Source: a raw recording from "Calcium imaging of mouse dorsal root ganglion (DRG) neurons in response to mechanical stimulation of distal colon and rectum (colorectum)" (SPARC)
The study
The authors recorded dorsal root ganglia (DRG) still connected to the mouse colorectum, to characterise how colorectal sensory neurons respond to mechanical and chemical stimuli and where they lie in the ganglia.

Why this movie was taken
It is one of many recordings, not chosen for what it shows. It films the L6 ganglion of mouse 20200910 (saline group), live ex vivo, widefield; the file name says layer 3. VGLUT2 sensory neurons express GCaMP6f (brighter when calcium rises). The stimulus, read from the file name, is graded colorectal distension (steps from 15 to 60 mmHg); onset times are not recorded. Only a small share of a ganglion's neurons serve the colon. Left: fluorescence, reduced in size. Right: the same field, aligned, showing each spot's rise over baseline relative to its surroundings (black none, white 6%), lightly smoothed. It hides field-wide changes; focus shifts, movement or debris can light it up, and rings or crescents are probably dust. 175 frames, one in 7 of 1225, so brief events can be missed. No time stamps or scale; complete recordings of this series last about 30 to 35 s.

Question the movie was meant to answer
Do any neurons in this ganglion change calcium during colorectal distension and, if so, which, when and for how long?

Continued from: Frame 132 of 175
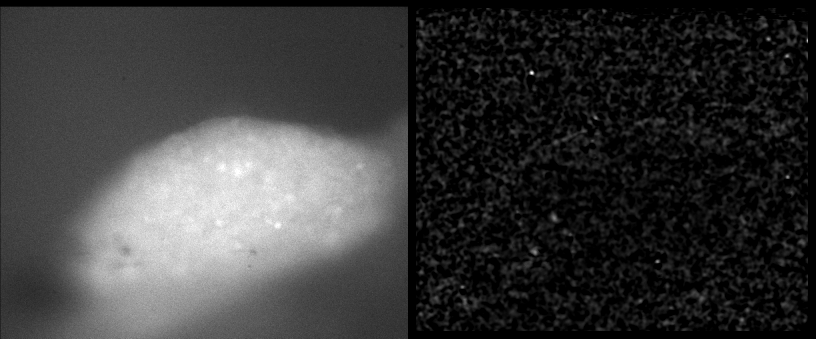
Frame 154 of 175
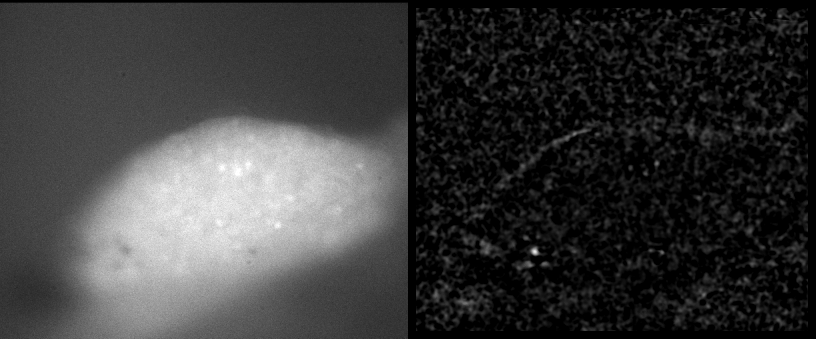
The deep L6 neuron finishes clearing its calcium and does not fire detectably again while the ganglion rests near its opening position. Its soma, still above background at first, is nearly lost in the grain about 0.4 s later. That pace suits the end of GCaMP6f decay after brief firing, although the last of the tissue's return, which narrows the blank border meanwhile, may have hastened the loss.

For the remaining 3 s or so, the spots on and beside the larger dark speck and the line along the upper margin persist, as displaced debris and tissue edge would. The upper cluster's faint elevation again appears with them, without a transient.

This return lasts about 4 s, against about 1.5 s before, and four displacements have now passed, as many as the pressure steps in the published protocol (PMC6513768). Distension is therefore very probably over. The cell's silence would fit a distension-sensitive afferent, but in another recording of this ganglion, focused at a neighbouring level, what appears to be the same cell fires strongly during this same period. Its silence here is thus not a fixed response to release, and a cell that fires only occasionally would look the same.

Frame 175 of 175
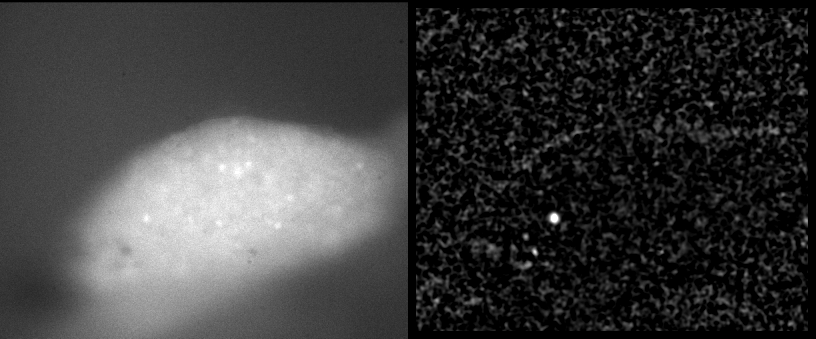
The neuron deep in the half nearer the dark specks now gives the movie's clearest and largest calcium response. Its soma is silent for about 1 s, brightens over some 0.8 s, dims within about 0.5 s, then climbs in steps to its brightest as the recording ends, some 11% above its quiet level, against about 3 to 4% for the earlier rises. It also stands out in raw fluorescence. The blank border, the margin and the debris spots stay nearly steady, so movement cannot explain it. The last frame is grainier, so its exact height is uncertain.

A first group of spikes, partly cleared, followed by further spikes whose calcium adds up before it can be removed would fit. In this kind of preparation transients begin to summate once spikes come faster than about one every 2 s (PMC6513768). The cell lies where the earlier rises were, so it is very probably the one that fired before.

It fires hardest about 6 s after the presumed end of the last distension, so stretch at that moment is not the cause. In another recording of this ganglion, what appears to be the same cell is also most active after the last step, so a delayed effect of strong distension is possible, but so is ongoing spontaneous firing. The upper cluster stays silent. The final rise is cut off before it decays.

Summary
VGLUT2 sensory neurons in the L6 ganglion report spiking through GCaMP6f: spikes travelling from a peripheral ending into the soma open calcium channels, and the signal fades as calcium is cleared. Taking about 0.19 s per frame, most neurons stayed quiet throughout, including the bright upper cluster, whose faint rises appeared and vanished with the tissue edge.

The whole ganglion was displaced four times for 4 to 5 s (roughly 1.5 to 6 s, 8 to 12, 14 to 18 and 20 to 24.5 s), each time farther, with returns of about 1.5 s between and a lasting return from about 25 s. These very probably mark four pressure steps: two other recordings of this ganglion move on the same frames, a distension recording from another mouse moves in similar growing steps, and a mucosal shear recording does not. The published protocol uses 5 s steps of 15, 30, 45 and 60 mmHg (PMC6513768).

One deep neuron, in the half nearer the dark specks, fired repeatedly: at about 4 and 5.5 s (first step), 8 and 10.5 s (second), 16 s (third), 22 and 24.5 s (fourth), and in a larger, summating response from about 30.5 s until the recording ended. All these rises lie at the same soma.

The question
Yes, one neuron changes calcium during distension. Seven rises of about 3 to 4% (starting near frames 20, 29, 42, 55, 85, 117 and 129) begin while the tissue is steady or before it moves; each takes about 0.4 s and fades over 1 to 2 s, as one or a few spikes would. The last response (frames 161 to 175) reaches about 11% and is cut off. Among the 25 most distinct other somata, none rose by more than about 1.3% between movements, so no second responder is shown.

Whether distension drives this cell is still not established. It fired in every step and in none of the brief pauses, but the steps fill over half the recording, and 7 of 11 onsets within them is no more than chance would give. Delays from step onset vary from about 0.3 to 2.3 s, the rises do not grow with pressure, and the strongest firing comes about 6 s after the last release. In the neighbouring focal level, apparently the same cell also fires outside the steps. Sparse ongoing firing fits best. Brief, weak or out-of-focus responses could have been missed.

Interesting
1. The ganglion's own displacement can serve as a missing stimulus record. It grows at each step in roughly the ratio 12, 16, 19 and 25, so the colon probably pulls on the ganglion through its nerve. Confidence is high for timing and moderate for pressure, since the shift need not be proportional. Synchronised pressure recording, with the nerve slackened, would test it.

2. The active neuron is busiest after the last step, here and at the neighbouring focal level. Strong stretch may leave a delayed after-discharge or sensitisation, or the cell may fire spontaneously in irregular groups; confidence in either is low. Rebound contractions are less likely if the bath contained nifedipine and indomethacin, as in the published preparation (PMC6513768). Long unstimulated baselines, steps in reversed order, and lidocaine on the nerve to show whether spikes come from the periphery would separate these.

3. Very few cells respond, although L6 held about 91% of the colorectal afferents in earlier work (PMC6513768), and the upper cluster is bright but silent. Responders may lie in other focal planes or innervate other tissue, and the cluster may express more GCaMP6f, hold high resting calcium or be injured; confidence in any one cause is low. High potassium would test whether the cells can respond, a viability dye would test injury, and retrograde tracing from the colon would test target.

